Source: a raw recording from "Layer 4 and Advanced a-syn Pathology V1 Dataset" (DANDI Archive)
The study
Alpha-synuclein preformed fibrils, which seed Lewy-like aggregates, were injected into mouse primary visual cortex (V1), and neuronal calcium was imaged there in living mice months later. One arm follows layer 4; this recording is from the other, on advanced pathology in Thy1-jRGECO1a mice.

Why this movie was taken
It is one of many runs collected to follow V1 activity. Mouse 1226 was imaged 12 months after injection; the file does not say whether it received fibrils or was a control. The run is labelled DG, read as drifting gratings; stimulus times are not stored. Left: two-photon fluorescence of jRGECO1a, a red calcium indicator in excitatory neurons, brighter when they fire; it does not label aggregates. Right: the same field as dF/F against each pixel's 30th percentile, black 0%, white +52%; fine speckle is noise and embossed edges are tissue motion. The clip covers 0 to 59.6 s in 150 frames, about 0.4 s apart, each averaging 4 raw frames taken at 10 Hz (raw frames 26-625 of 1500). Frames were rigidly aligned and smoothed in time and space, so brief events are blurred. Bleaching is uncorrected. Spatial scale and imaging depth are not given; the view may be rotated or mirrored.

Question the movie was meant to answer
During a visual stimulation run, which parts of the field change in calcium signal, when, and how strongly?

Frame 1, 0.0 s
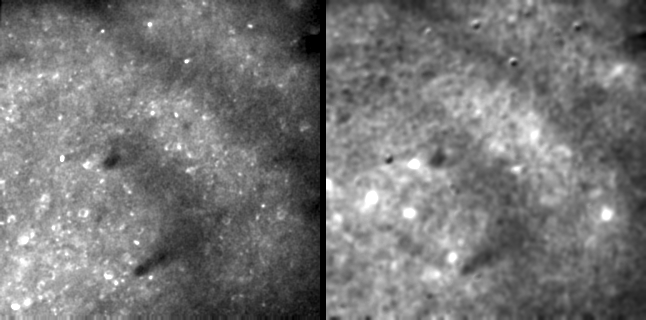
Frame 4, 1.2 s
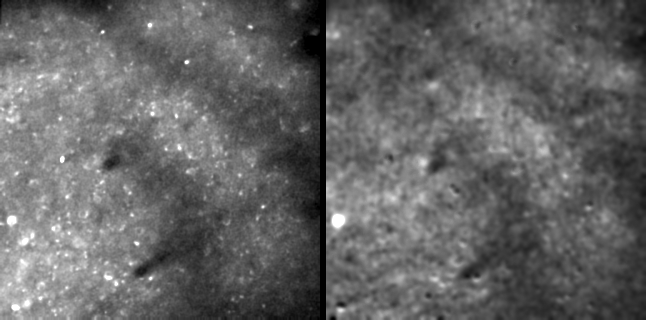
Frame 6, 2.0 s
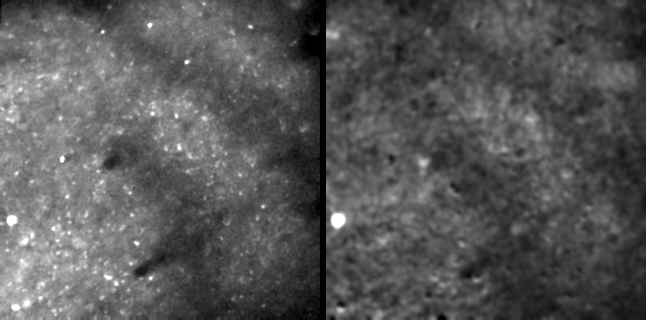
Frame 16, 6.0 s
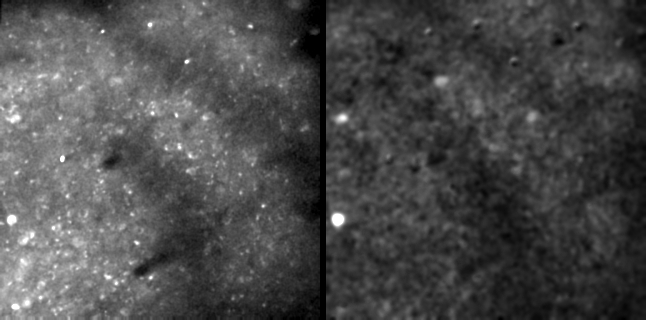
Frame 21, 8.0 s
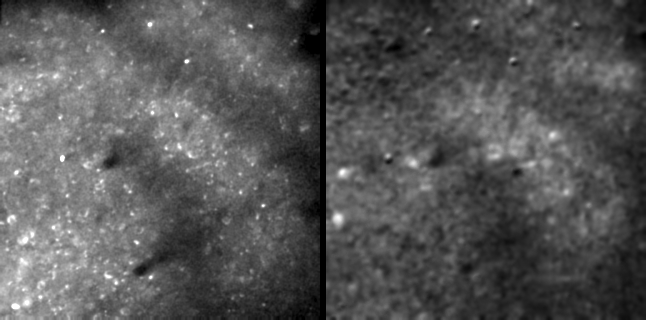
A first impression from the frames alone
Much of the neuron set active at the opening is active together again 20 s later. Seen in frames: by position in the sheets, three somata bright at 0.0 s are lit together again at 20.0-20.4 s. Two lie between the vessels and the field edge. The third, on the band's far side, ends the 'row' described in the notes. The two vessel-to-edge cells also glow together at 11.6 s, and one returns at 24.4-25.2 s and 40.8 s. The notes treated the opening cells and the 20 s row as unrelated. Inference: this is a recurring ensemble, called by the same stimulus condition or by spontaneous reactivation. These times fall near multiples of 4 s but skip several cycles, so it does not simply answer every cycle. The re-formation is partial: the lower-vessel cell is missing and the vessel-side spot is displaced.

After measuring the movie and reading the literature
Three cells co-activate repeatedly; the opening pattern does not
Three nerve cells that are bright when the clip begins brighten together again about 12 and 20 seconds later more often than chance predicts, but they are only three of the eight clearest opening spots, two of them return faintly at 20 seconds, and shared stimulus preference would do this ordinarily.

The question was whether cells lit at the start of this V1 grating run return together 20 s later. The test that would name the cause, alignment to grating identity or running, cannot be run: neither is stored.

'Much of the set' fails. Three of eight clear opening spots return at 20 s, two of them faintly; five do not, and the brightest row cells at 20 s other than A were silent at the opening. With automatic ROIs four reappear where about two are expected, which 15% of later windows match or exceed, and whole-pattern similarity is not above shuffles (p=0.11). The 'displaced' vessel-side spot is a second source about 7 px away.

The three named cells are real. The far-side soma A has matching footprints (r 0.84) and rises of 0.43 and 0.53 after neuropil subtraction; B and D return at 0.15 and 0.09. At about 12 s all three rise together, including A, which the reader missed.

The narrow claim, that A, B and D tend to fire together, holds better. After the opening they coincide in two episodes where shuffles give 0.1 (p=0.004), and a third appears at a looser threshold. With 20 s held out they are still the best of 120 triples of opening cells, p=0.006 after correcting for that search. With 12 s removed too, the corrected p is 0.12, so those two episodes carry much of the evidence. Shuffles keeping the 4 s phase rank it 4th, or 1st with 20 s masked, of 196. A and B alone are uncorrelated (p=0.18); D links them. Image shift does not explain it.

Processing matters. Uncorrected bleaching, a clip-wide baseline and a field-wide opening transient exaggerate the opening in the right panel. Averaging blurs events to about 1 s, so order within an episode is unknown. The clip begins inside the opening event. Local subtraction and blur-preserving shuffles argue against these creating the triple.

Overlapping tuning with variable responses is the ordinary explanation, but inferred. Two other grating movies lock strongly to 4 s and a third weakly; the spontaneous run does not. This movie's cells do not lock either, which speaks against a simple stimulus account and leaves spontaneous or arousal-driven co-activation open. The same cells could not be followed, since this mouse's other runs show different fields.

No source analysis was found. Recurring, partly reassembled co-active groups in mouse V1 are established with far more data (PMC8376248). Treatment of this mouse is unknown, so nothing here bears on synuclein pathology.

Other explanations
1. Spontaneous or state-driven co-activation (running, arousal): about 28%. For: no 4 s locking here; no behaviour record. Against: few separated cells share it, not the field.
2. Chance plus post hoc choice: about 17%. For: the cells were chosen by eye because of 20 s; A-B r 0.13 (p 0.18); with 12 s and 20 s both removed the corrected p is 0.12; 0.5% of random ROI triples do as well, and with 86 ROIs there are very many triples; counts of coactive opening cells do not exceed shuffles for the clip maximum (p 0.25-0.92) and only reach 0.05-0.19 in the 20 s window. Against: corrected p 0.006 with 20 s held out.
3. Motion, focus, neuropil or processing: about 5%. The opening has a field-wide transient (mean display 124 falling to 60 in 12 frames), uncorrected bleaching, a clip-wide baseline and a slightly lower template match (0.82), so the right panel overstates early brightness. Averaging 4 raw frames plus 1-2-1 smoothing blurs events to about 1 s, making near-coincidences look simultaneous and hiding order. The clip starts at raw frame 26, so the opening event is cut off at its onset. Against: compact local-subtracted footprints, and shuffles keep the same blur.

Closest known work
Nearest: PMC8376248 (opened, passages): coactive V1 ensembles recur in spontaneous and grating-evoked activity, tested against circular-shift surrogates; fewer than half of active neurons are active again even 5 min later. Same: partial, recurring co-activation in mouse V1. Differs: GCaMP6, known stimulus times, many repeats. Left as new: only that three cells do this in one jRGECO1a mouse of unknown treatment.
PMC6181368 (opened, passages): Thy1-jRGECO1a V1 neurons respond to preferred grating directions, single trials shown; the passages read contain no ensemble analysis.
PMC8643497 (opened, passages): after striatal fibril seeding, S1 pairwise correlations rise during whisking but not at rest; a group comparison this movie cannot provide.
PMC11015011 (not opened; abstract): stimulus-evoked V1 ensembles.

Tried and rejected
Same-field matching in the other two movies of mouse 1226: fields differ by eye.
A 20 s stimulus period: population similarity at lag 20.4 s z 3.35, family-wise p 0.09; it is stronger (z 5.0, uncorrected) without the A/B/D ROIs, so it is not specific to them; absent in the other run of 1226.
4 s locking here: absent (R 0.06), though the same measure finds it in two other grating movies.
Alignment to stimulus identity, running and the raw 1500 frames: could not be run.
A first footprint script failed on indexing and was rerun.

